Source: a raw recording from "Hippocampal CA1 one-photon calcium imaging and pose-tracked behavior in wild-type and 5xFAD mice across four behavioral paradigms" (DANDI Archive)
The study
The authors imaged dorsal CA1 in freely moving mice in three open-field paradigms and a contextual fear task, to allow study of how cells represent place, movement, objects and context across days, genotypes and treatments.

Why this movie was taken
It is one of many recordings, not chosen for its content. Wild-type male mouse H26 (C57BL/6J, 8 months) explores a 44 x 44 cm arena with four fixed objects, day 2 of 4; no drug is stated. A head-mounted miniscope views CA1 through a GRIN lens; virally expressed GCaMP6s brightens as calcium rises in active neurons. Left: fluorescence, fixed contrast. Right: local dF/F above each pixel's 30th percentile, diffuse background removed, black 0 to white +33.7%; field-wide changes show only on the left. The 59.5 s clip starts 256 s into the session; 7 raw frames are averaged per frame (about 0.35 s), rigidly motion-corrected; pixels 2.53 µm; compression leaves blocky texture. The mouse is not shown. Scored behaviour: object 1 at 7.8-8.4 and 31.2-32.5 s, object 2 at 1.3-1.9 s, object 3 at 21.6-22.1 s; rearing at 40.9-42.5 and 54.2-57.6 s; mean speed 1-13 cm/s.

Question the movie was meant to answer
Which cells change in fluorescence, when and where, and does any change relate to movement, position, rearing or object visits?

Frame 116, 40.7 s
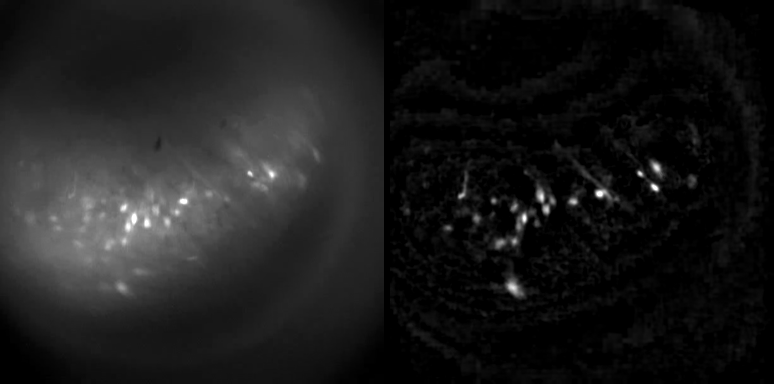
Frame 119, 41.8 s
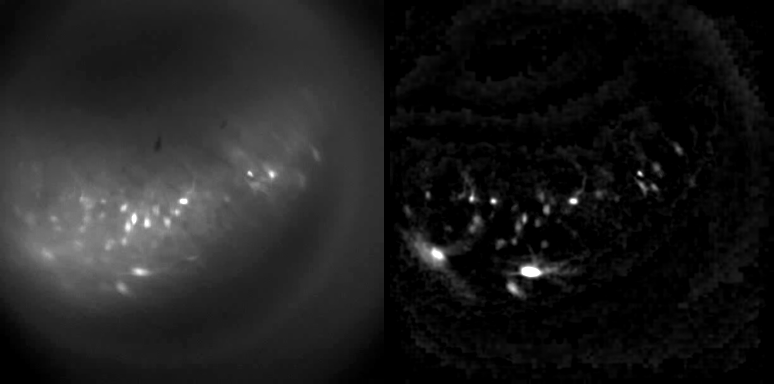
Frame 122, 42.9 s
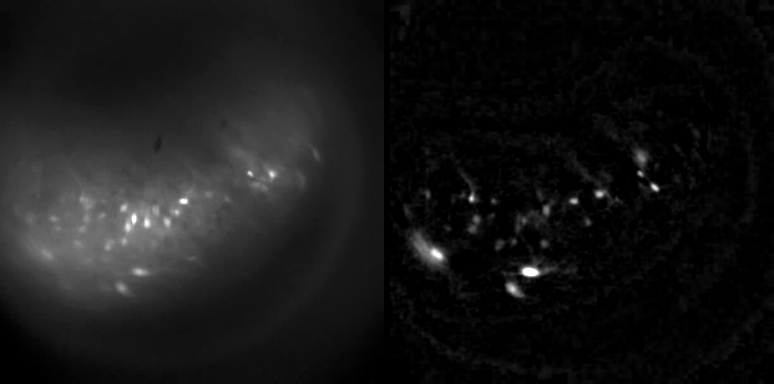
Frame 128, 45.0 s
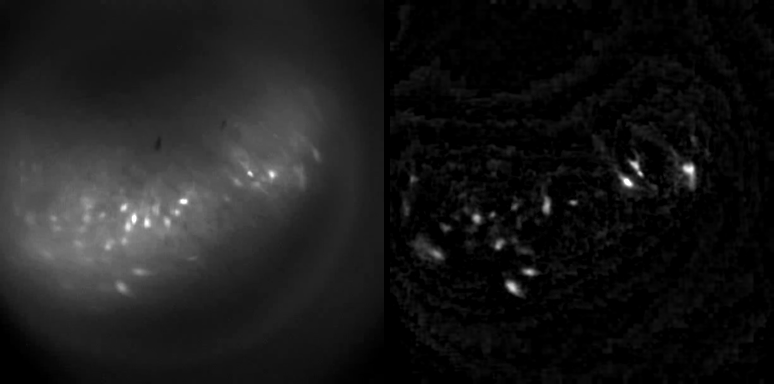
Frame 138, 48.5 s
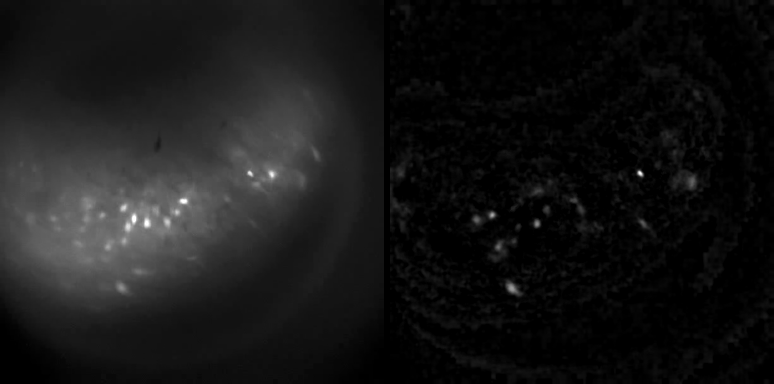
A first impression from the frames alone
One neuron with transverse dendrites saturates late in both rears, at two different places. Frames: the same-looking soma is at the dF/F ceiling by 41.8 s (rear 40.9-42.5 s) and by 57.4 s (rear 54.2-57.6 s). Processes extend sideways and one rises toward the cluster. Background: the first rear was at the wall and the second in the centre zone, so one place field is less likely. Inference: it may signal late rear or descent, as a vertical-movement cell or a posture-modulated interneuron. Against this, there are only two events, it rose weakly at 15.6 s without a rear, and a later clip had a rear with no response. Focus shifted in the second rear, perhaps toward this cell's plane, so the larger dendritic tree then may be partly optical.

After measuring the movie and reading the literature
Neuron flashed in two rears, coincidence not excluded
One of 72 active sites in a mouse's hippocampus lit up strongly once during each of the two times the mouse reared, but at different moments of the rear and not in the one rear filmed the next day, so coincidence remains the likelier reading.

The tests that would decide this, many rears with full-session traces, position and head pitch, cannot be run here. The one available repeat came out against the claim: on day 3 the same cell was flat through the only rear, 0 of 1.

What is seen is sound. A neuron at the lower edge of the CA1 cell band is nearly quiet, then produces two very large calcium transients: +92% at 41.8 s and at least +121% at 57.8 s in the raw panel, with sideways processes and one rising branch. They are the same neuron: centroids agree to 0.2 pixels and images correlate at 0.98. Sharpness drifted before event 2 and improved around its peak, so focus may affect the visible dendrites, but not a roughly 19-fold jump with unchanged soma shape; event 1 had no focus loss. The events are in the raw panel, so the background subtraction did not make them.

Two corrections. The faint start of event 2 at 57.0 s is mostly a tilted neighbour that fires separately on day 3. And the timing is not shared: event 1 is full 0.9 s after rear onset with 0.7 s to go, while event 2 rises 3.2 s after onset, straddles the scored end and peaks after it. Averaging to 0.35 s adds uncertainty there.

Is it a rear signal? One of 72 active sites has onsets in both rears, and shifted rear windows give at least one such site 41% of the time; population onsets in rears are at chance (14 against 13.25). That null counts small events. With only strong events, the match is reached in 5-10% of shifts, and in 2-3% for late halves of the rears, a window this cell itself suggested. At intermediate thresholds it is 15% and 6-8%. These are post hoc and uncorrected, so I treat coincidence as likelier (about 72%) but do not exclude a link (about 18%). Against a link are a weak event at 15.6 s without a rear and a raised trace at the start of the day-3 clip with no rear scored then. In other mice, rears held excess events in one of three (H09), not in H39 or H08; this says nothing about this cell.

Cell type and mechanism are untested. Horizontal processes fit an oriens interneuron like those in PMC6428725, but also a tilted pyramidal cell. Hippocampal engagement in rearing is already known (PMC10105745); a place-independent late-rear cell would be the new part, and two events cannot establish it. No paper of this dataset was found.

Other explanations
1. Rear-, descent- or posture-related firing: about 18%. For: both strong events overlap rears, one by the wall and one in the centre zone; strong-event shift p about 0.05-0.10. Against: different phase, a weak event without a rear, raised trace at day-3 clip start without a scored rear, no response in the day-3 rear.
2. Place, view direction, speed or arousal tuning that coincided with the rears: about 8%. Only coarse zone labels are given, so place is not excluded; not testable here.
3. Optical artefact making the events: about 2%. For: sharpness (cell excluded) falls from 5.0 near 48 s to 3.63 at 57 s and is recovering at 58-59 s; dark-speck contrast also dips, to 16.8 at frame 161, with 18.0 at frame 163 and 20.8 at 164 (frame labels follow the 0-based list in a check, so add 1 for file frames). Thus one optical measure improves about when event 2 peaks. Against: a roughly 19-fold rise of the demixed trace, unchanged soma shape, fast rise and slow decay, and no loss of sharpness in event 1. Focus may still alter how much dendrite is seen.
4. Two neighbouring cells mistaken for one: applies to frame 162 only.
5. Cell type: a horizontal oriens interneuron, or a tilted pyramidal cell with basal skirt and apical dendrite. Inferred and undecided.

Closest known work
PMC10105745 (opened) is nearest: silencing rat dorsal hippocampus during rearing impairs spatial memory; it reviews raised theta in rears and cites Barth et al. 2018 for field-potential and unit evidence of a distinct hippocampal mode in rears (Barth not opened). Same: hippocampal engagement in rearing. Different: no imaged single cell and no late-rear response in the passages read. What would be left as new, a single CA1 cell firing late in a rear independent of place, is not established here.
PMC12509495 (opened): septo-hippocampal cholinergic signal modelled with rearing; rearing term p=0.107, interaction with phase p=0.045. Different: photometry, not CA1 cells.
PMC6428725 (opened): soma and horizontal-dendrite calcium in identified CA1 oriens/alveus interneurons, running against immobility. Same: horizontal processes light with the soma. Different: head-fixed, no rearing.
PMC9744181 and PMC8775446 (opened by word search): CA1 imaging during exploration; no match for rearing words.
PMC7160108 (abstract only): tilt-tuned head-direction cells outside CA1.

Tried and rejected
Motion (shifts <=0.1 px). Different cells in the two events (correlation 0.98; neighbour separated). Focus as sole cause. Display saturation (raw panel used). Processes in the 15.6 s event: peak too weak.
Averaging and excerpting: 7-frame averaging (0.35 s) blurs onset by up to a frame, which matters for event 2 at the rear's end. The 59.5 s excerpt leaves only two rears and cuts off event 2's decay. The 30th-percentile baseline and 50 px median cannot make the events, which are in the raw panel. Depth projection in one-photon imaging may overlay neighbours' processes.
My first null (41%) was threshold-dependent; strong events alone give 5-10%, and I have narrowed the conclusion from 'matches chance' to 'not excluded'. Some of the 72 sites may be processes, not cells. The survey can detect an excess (H09 p=0.011, one of five movies, uncorrected).

